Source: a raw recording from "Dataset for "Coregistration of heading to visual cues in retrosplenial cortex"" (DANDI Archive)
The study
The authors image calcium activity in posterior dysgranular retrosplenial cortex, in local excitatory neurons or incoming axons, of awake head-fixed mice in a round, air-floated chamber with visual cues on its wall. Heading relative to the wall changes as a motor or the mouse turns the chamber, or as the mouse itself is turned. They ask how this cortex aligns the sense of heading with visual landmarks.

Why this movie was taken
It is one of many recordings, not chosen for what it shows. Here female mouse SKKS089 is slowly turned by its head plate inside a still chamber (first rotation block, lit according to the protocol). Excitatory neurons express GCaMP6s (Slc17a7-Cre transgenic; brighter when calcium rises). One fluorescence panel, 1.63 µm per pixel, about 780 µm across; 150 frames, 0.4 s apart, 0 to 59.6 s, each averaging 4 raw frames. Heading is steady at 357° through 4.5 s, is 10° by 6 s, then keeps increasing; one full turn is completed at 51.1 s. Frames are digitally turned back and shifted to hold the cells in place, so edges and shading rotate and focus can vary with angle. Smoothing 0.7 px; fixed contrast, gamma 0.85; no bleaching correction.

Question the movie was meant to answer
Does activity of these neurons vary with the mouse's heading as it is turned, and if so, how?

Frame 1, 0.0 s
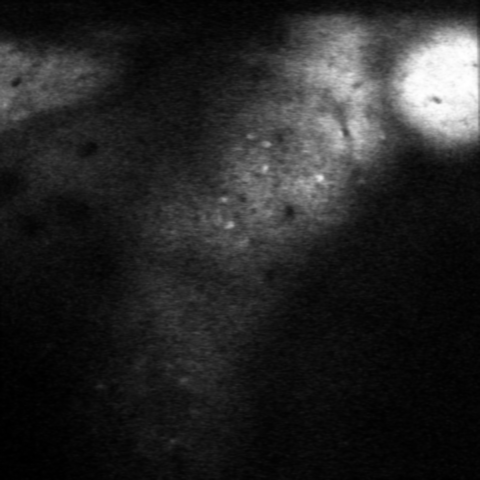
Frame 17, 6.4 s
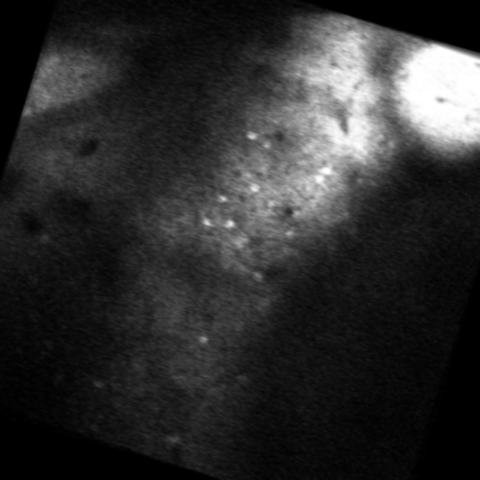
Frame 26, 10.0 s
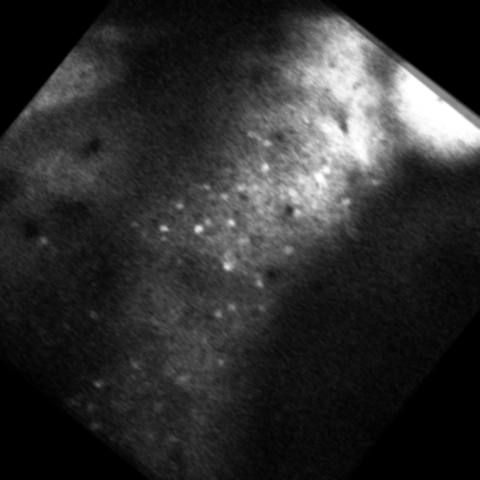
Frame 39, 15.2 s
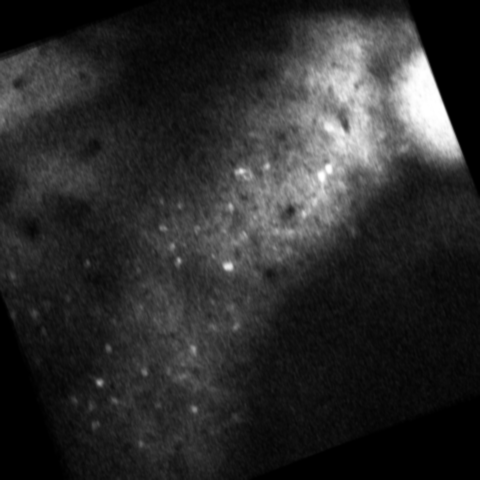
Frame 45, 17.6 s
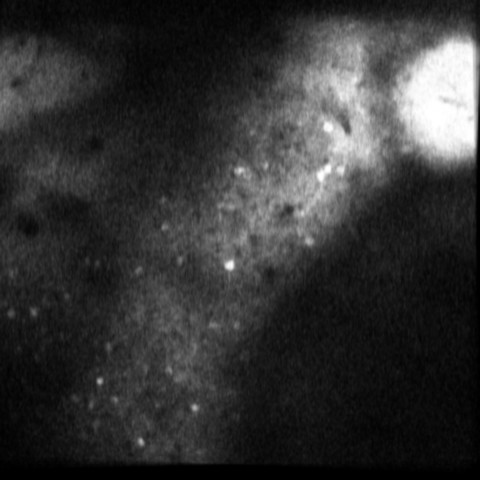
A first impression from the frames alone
The population active at a revisited heading is mostly different, although the tissue is well aligned. Over the 47° covered twice, vessel outlines match closely between passes. Only 5 of 31 sites active at 5.2-10.4 s were active again at 52-59.6 s, against about 3 expected by chance (notes). The strongest first-pass central-band somata stay dark, while a dark-edge soma that was silent then is bright. A code locked to heading or to the wall view predicts better return within one minute. Inference: most of these cells may follow elapsed time, arousal, rotation history or turning speed, or may be heading-tuned but unreliable from lap to lap. The first pass also included rest and motion onset, which the second did not.

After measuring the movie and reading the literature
Different cells light up on second pass
When a slowly turned mouse faced the same direction again about 46 seconds later, only 4 of the 31 brightest brain cells from the first pass regained half their brightness and others lit up, a repeat rate within or near the range seen in three movies with the head held still, so nothing unusual is needed to explain it.

What could not be tested comes first: this movie has one 47° overlap, no z-stack and no record of behaviour, so the cause of turnover in individual cells is untested.

The observation holds. The mouse faces 357-44° twice, about 46 s apart. Of the 31 strongest first-pass sites, 4 regained half their brightness on the second pass and 8 crossed an activity threshold, with 7.2 expected by chance. The bright central-band somata are dark, and a dark-edge soma silent before is among the brightest. There is no heading-matched diagonal. The number depends on the rule: faint sites raise overlap above chance (43 vs 24.1), short matched windows give 7-11 of 31, and restricting to sites seen at this depth gives 11 against 14.3 expected.

The tissue is nearly, not exactly, the same. Texture away from cells matches across laps at 0.83, equal to about 30° of turning within a lap. Better-matched sites returned more often at one threshold (8/13 vs 5/32) but not overall (rho 0.19, p=0.21). Rotation and derotation of a tilted field could therefore account for part of the loss. Four-frame averaging and fixed contrast could not make individual cells vanish while others brighten. The one-minute excerpt leaves a single pair of passes.

Is the turnover unusual? In three fixed-head movies, one from the same mouse, 102/407, 165/644 and 63/445 active sites (0.25, 0.26, 0.14) returned one lap later, no more than at other headings (0.24, 0.25, 0.15). The same short-window rule gives 0.29 here. Against this reading, with long windows the strongest sites return at 4/31 here (0.13) but 0.16-0.38 there, although those movies turn faster and windows cannot match in both time and angle. A weak heading signal is detectable in two of the three, so the measure is not blind. The other two head-turned movies lose the plane and cannot test the point.

The reader's premise, that a heading code should bring most cells back, does not fit this population: the source paper classes 452 of 3179 cells as heading neurons, and electrophysiology finds 36 of 359 head-direction units but 224 tuned to turning speed. Inferred: ordinary unreliability, fewer active cells on the second pass (45 against 20-24 in equal windows) and some depth change suffice. Elapsed time, arousal or rotation history cannot be singled out. Nothing is left as new except the count. One caution: in this movie apparent heading tuning tracks focal plane.

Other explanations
1. Residual focal-plane mismatch (main cause 0.25; contributor 0.6). FOR: mismatch equal to about 30° of turning; sites with local texture >0.85 returned 8/13 against 5/32 (Fisher p=0.004, threshold chosen after looking); strongest-site return lower than fixed-head with long windows. AGAINST: fixed-head texture across laps is only slightly better (0.86-0.88) with low return too; only 2/7 returned above 0.90, overall rho 0.19, p=0.21.
2. State, motion onset, arousal or walking (main cause 0.15). FOR: 20/45 strong lap-1 sites already active at rest; active count 45 to 20-24. AGAINST: rest-silent sites returned no better (ratio 0.24 vs 0.32). No behavioural covariate available: untested.
3. Real change of heading map or cue anchoring (0.03). FOR: no diagonal. Not testable with one overlap; the paper finds matched preferences on average across conditions.
4. Bleaching, saturation, display (<0.02): other cells reach SNR >30 in lap 2; no saturation at the dark-edge soma; paper states bleaching <1%/min.

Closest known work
Nearest, PMC10082791 (opened, passages): same data; 14.2% heading-selective cells predict that most active cells need not return. Differs: tuning averaged over trials. Left as new: only the count from one lap pair.
PMC8823706 (opened, passages): 36/359 retrosplenial units head-direction, 224/359 angular-head-velocity tuned, velocity tuning kept in passive rotation. Same area and kind of motion; electrophysiology, no lap-return measure.
PMC7438634 (opened, passages): retrosplenial visual and locomotion responses, many stable over weeks; different stimulus and time scale, and it points to stability in visually driven cells, so it does not support turnover.
PMC8397750 (opened, passages): visual cortex, high trial-to-trial variability to a repeated movie; different area.
Abstract only: PMC9481246 (behavioural state and apparent drift), PMC7318612 (z-motion artefacts).

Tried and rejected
A check failed on a formatting error. Overlap at loose thresholds is above chance but inflated by sites seen only at mid-lap depths. Population correlation against heading difference looks strongly tuned here (0.17 to -0.39) and return beats other headings (0.29 vs 0.06), but site-free texture follows the same curve, so neither shows heading coding. The a check benchmark used unequal window lengths; repeated with matched lengths and a matched strongest-site rule. An activity-drop estimate (0.33 to 0.16) used sites chosen partly by early peaks; replaced by equal-window counts. Two head-turned movies rejected as replicates. Soma (376,182) was first mistaken for the dark-edge cell.

